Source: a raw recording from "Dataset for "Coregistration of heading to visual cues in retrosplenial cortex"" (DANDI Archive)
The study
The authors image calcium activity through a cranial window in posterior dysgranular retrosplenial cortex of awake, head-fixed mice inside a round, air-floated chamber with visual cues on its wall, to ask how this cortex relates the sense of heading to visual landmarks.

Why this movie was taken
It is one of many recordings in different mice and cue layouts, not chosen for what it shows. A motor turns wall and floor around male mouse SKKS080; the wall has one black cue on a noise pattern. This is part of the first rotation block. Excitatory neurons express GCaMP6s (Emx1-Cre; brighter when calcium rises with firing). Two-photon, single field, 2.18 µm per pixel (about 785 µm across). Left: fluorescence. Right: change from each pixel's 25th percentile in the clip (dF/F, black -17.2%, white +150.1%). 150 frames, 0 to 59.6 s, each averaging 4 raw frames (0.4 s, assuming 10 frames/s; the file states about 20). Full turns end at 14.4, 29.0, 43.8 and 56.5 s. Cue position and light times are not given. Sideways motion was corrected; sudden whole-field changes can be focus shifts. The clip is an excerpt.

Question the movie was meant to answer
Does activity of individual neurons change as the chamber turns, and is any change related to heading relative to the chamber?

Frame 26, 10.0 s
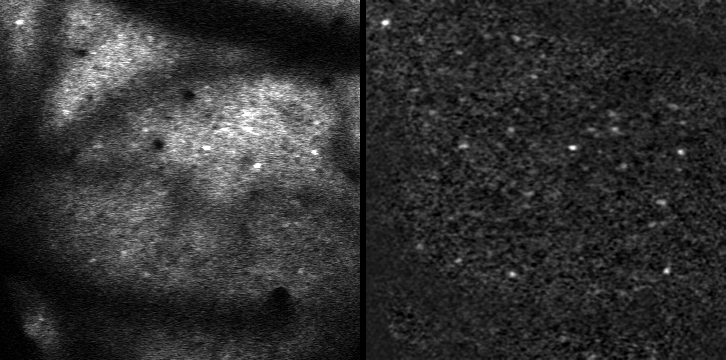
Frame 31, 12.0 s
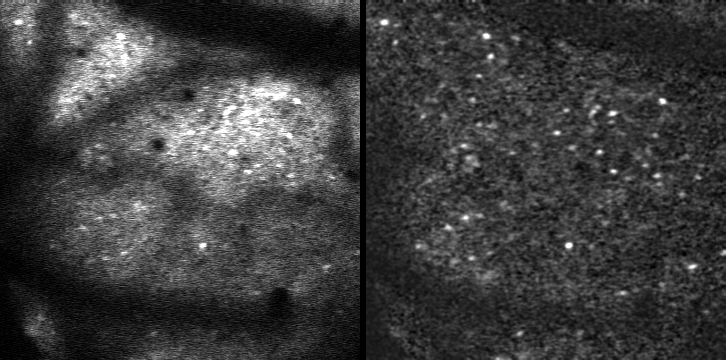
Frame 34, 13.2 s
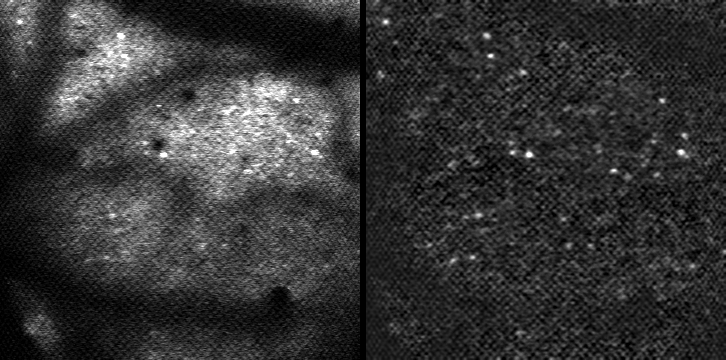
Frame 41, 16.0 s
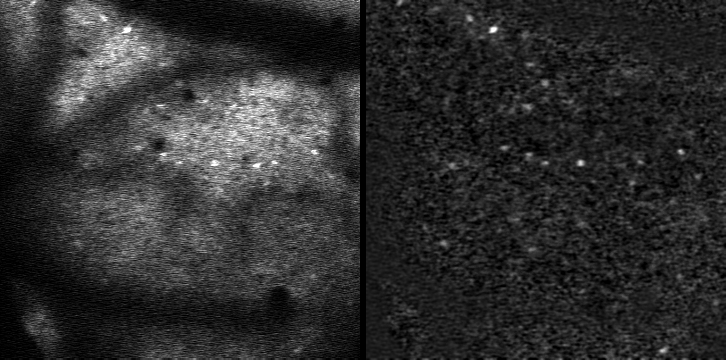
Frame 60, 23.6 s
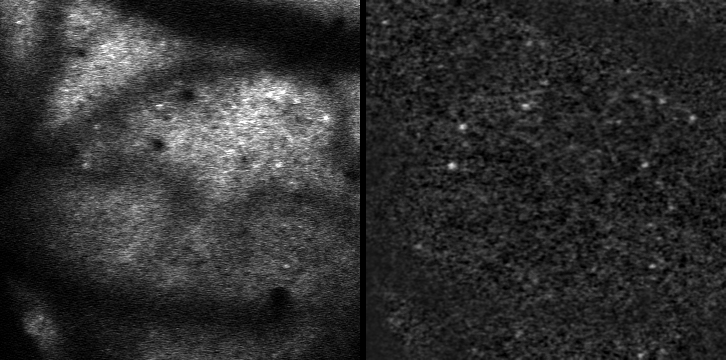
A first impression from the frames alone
A spatially dispersed group recurs near 25–45° chamber heading on all four turns. The upper-edge area and inner-end cells are raised at 5–6, 19–20, 34–35 and 48–49 s, with variable smaller-patch partners. This is the best evidence in the clip for a link to chamber angle. The members are intermingled with silent cells across a vessel, so a local wave or a single focus patch does not explain them easily. The chamber often slows just before this angle and the image texture changes slightly there, so heading, cue view, a mechanical event and movement remain possible.

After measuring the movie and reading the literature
Cell group tracks chamber slowing, not just heading
In one mouse, 17 scattered retrosplenial neurons tend to fire together as the motor-driven chamber passes an angle where it usually slows; they did so clearly on 7 of 9 passes in two recordings and not at all on the one pass that hardly slowed, so the firing may reflect slowing as well as, or instead of, heading.

First, the limits: the decisive experiment, moving the chamber's slow spot relative to cue and floor, cannot be run here, and one direct test of the slowing idea came out null: depth of slowing does not significantly predict the response at the slow spot (rho=-0.51, p=0.16, n=9). Running, pupil and cue position are unavailable.

The sighting itself holds. As the chamber turns, 17 of 400 segmented retrosplenial neurons are raised on at least three of four 20-50 deg passes, against 1.7 expected by chance, and 4 of 400 on all four. Groups chosen on three turns peak at 25-45 deg on the fourth, 4 of 4 times. The cells lie at the upper edge, inner end and smaller patch, and also further right and low, among silent neighbours. Single-plane imaging with 0.4 s averaging cannot create this, though the excerpt covers only 600 of 1950 raw frames.

A second recording of the same field, rec_16005610, shows 14, 0, 14, 4 and 7 of the 17 cells on five passes. Over both recordings, 7 of 9 passes are clear, 1 is weak and 1 absent. The absent pass is the only one where the chamber hardly slowed (27.7 deg/s; others 6-19). By chance the single failure would be the fastest of nine with p=0.11, so this alone proves little.

A further test helps. At a second range, 150-230 deg, slower passes recruit the group more over all 8 usable passes (rho=-0.79, p=0.02), although speed there also rises with time in each recording. Away from the slow spot, activity follows slowness (r=0.58 and 0.36), with 16 and 13 of 17 cells positive, but the median cell in rec_16005610 is weak (0.13).

I favour a contribution from slowing or re-acceleration, or the mouse's reaction to it, probably combined with heading (about 60%). Heading or cue view alone remains possible (about 30%): onset is fixed at 19-21 deg in the main movie, and a heading model with calcium dynamics transfers about as well as a speed model. The cause is untested.

The claim covers one field in one mouse. In four other movies the cells cannot be matched; one has a slowing-linked group at its own slow angle only, three have none.

The source reports heading-selective cells and resamples speed variations away; its trial-shift test cannot separate heading from a chamber-locked speed change, which is my inference and not shown to affect its conclusions. The nearest opened paper, PMC8823706, already has retrosplenial cells tuned to angular velocity, some negatively, and driven by a rotating surround. What is left as new is this same-cell response near chamber slowing with the head still, a new case of a known kind.

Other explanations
1. Heading or cue-view tuning alone (about 30%).
FOR: half-rise at 19-21 deg on 4 of 4 main passes despite minima of 6-18 deg/s; same cells near the same angle in a second recording; heading cells are 14.2% in the source.
AGAINST: silent pass, where a calcium heading model predicts 0.86 and -0.06 was seen; recruitment at 150-230 deg depends on speed. A one-pass lapse of attention or anchoring is not excluded; similarity to the main movie later in that turn is low (-0.04 to 0.16), so it only weakly argues against one.
2. Arousal or movement bout alone (about 7%).
FOR: r with the global trace 0.21 and 0.49; other cells are also raised on some passes (32% on pass 1 and 19% on pass 3 of rec_16005610).
AGAINST: large global events at 12, 31 and 41 s recruit the group weakly or not. No behaviour data.
3. Focus shift, motion, averaging, excerpt or display (about 3%).
Both panels come from one focal plane with no depth projection; 4 raw frames are averaged (0.4 s), which blurs timing but cannot make the same compact cells return in two recordings. The change panel's clip percentile affects contrast; I measured the left panel. No repeated frames (minimum frame difference 15.4 and 13.3 grey levels); 0.2% of pixels saturated. The excerpt is 600 of 1950 raw frames, so 4 turns may not represent the whole block.
4. Chance or selection: rejected by held-out turns and the independent recording, though the core was chosen in the main movie, so its effect there is inflated.

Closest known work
Nearest opened: PMC8823706 (Keshavarzi 2022, in part). Same: RSC cells tuned to angular head velocity, some negatively, and 52 of 120 responding to both vestibular rotation and a rotating visual surround. Differs: mainly vestibular, units, no chamber turning under a still head.
PMC10082791 (source, in part): same preparation, heading-reliable cells; chamber slowing not treated.
PMC7438634 (Powell 2020, in part): 17.1% of RSC excitatory cells fall and 25.9% rise with run speed in darkness; no rotating chamber.
PMC10932540 (in part): RSC head-direction coding and its modulation by angular velocity; tetrodes.
PMC13181125 (keyword passages): nothing on rotation slowing.
Hennestad 2021: cited in PMC10932540, searched, not found, not read.
Left as new: a same-cell group in one field of one mouse that follows chamber slowing with the head still, and the confound of a chamber-fixed slow spot with heading.

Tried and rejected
- Motion, focus, texture: do not explain the group; texture match dips next to pass 3 only.
- Global arousal alone: see rivals.
- Graded effect of slowing depth at the slow spot: not significant.
- Dwell-time heading model: does not predict the silent pass, not excluded overall.
- Slowness-linked group by held-out half: main 0.87, rec_16005610 0.71 (positive controls), rec_16005616 0.60 but 0.11 away from its slow spot, rec_16005613 -0.12, rec_16005648 -0.19, rec_16005708 0.03. Null results in 3 of 4 other fields limit any wider claim; their slowings are mostly shallower.
- Held-out away-from-spot r in main and rec_16005610 falls to 0.35 and 0.36.
- Same cells in rec_16005613: fields differ.

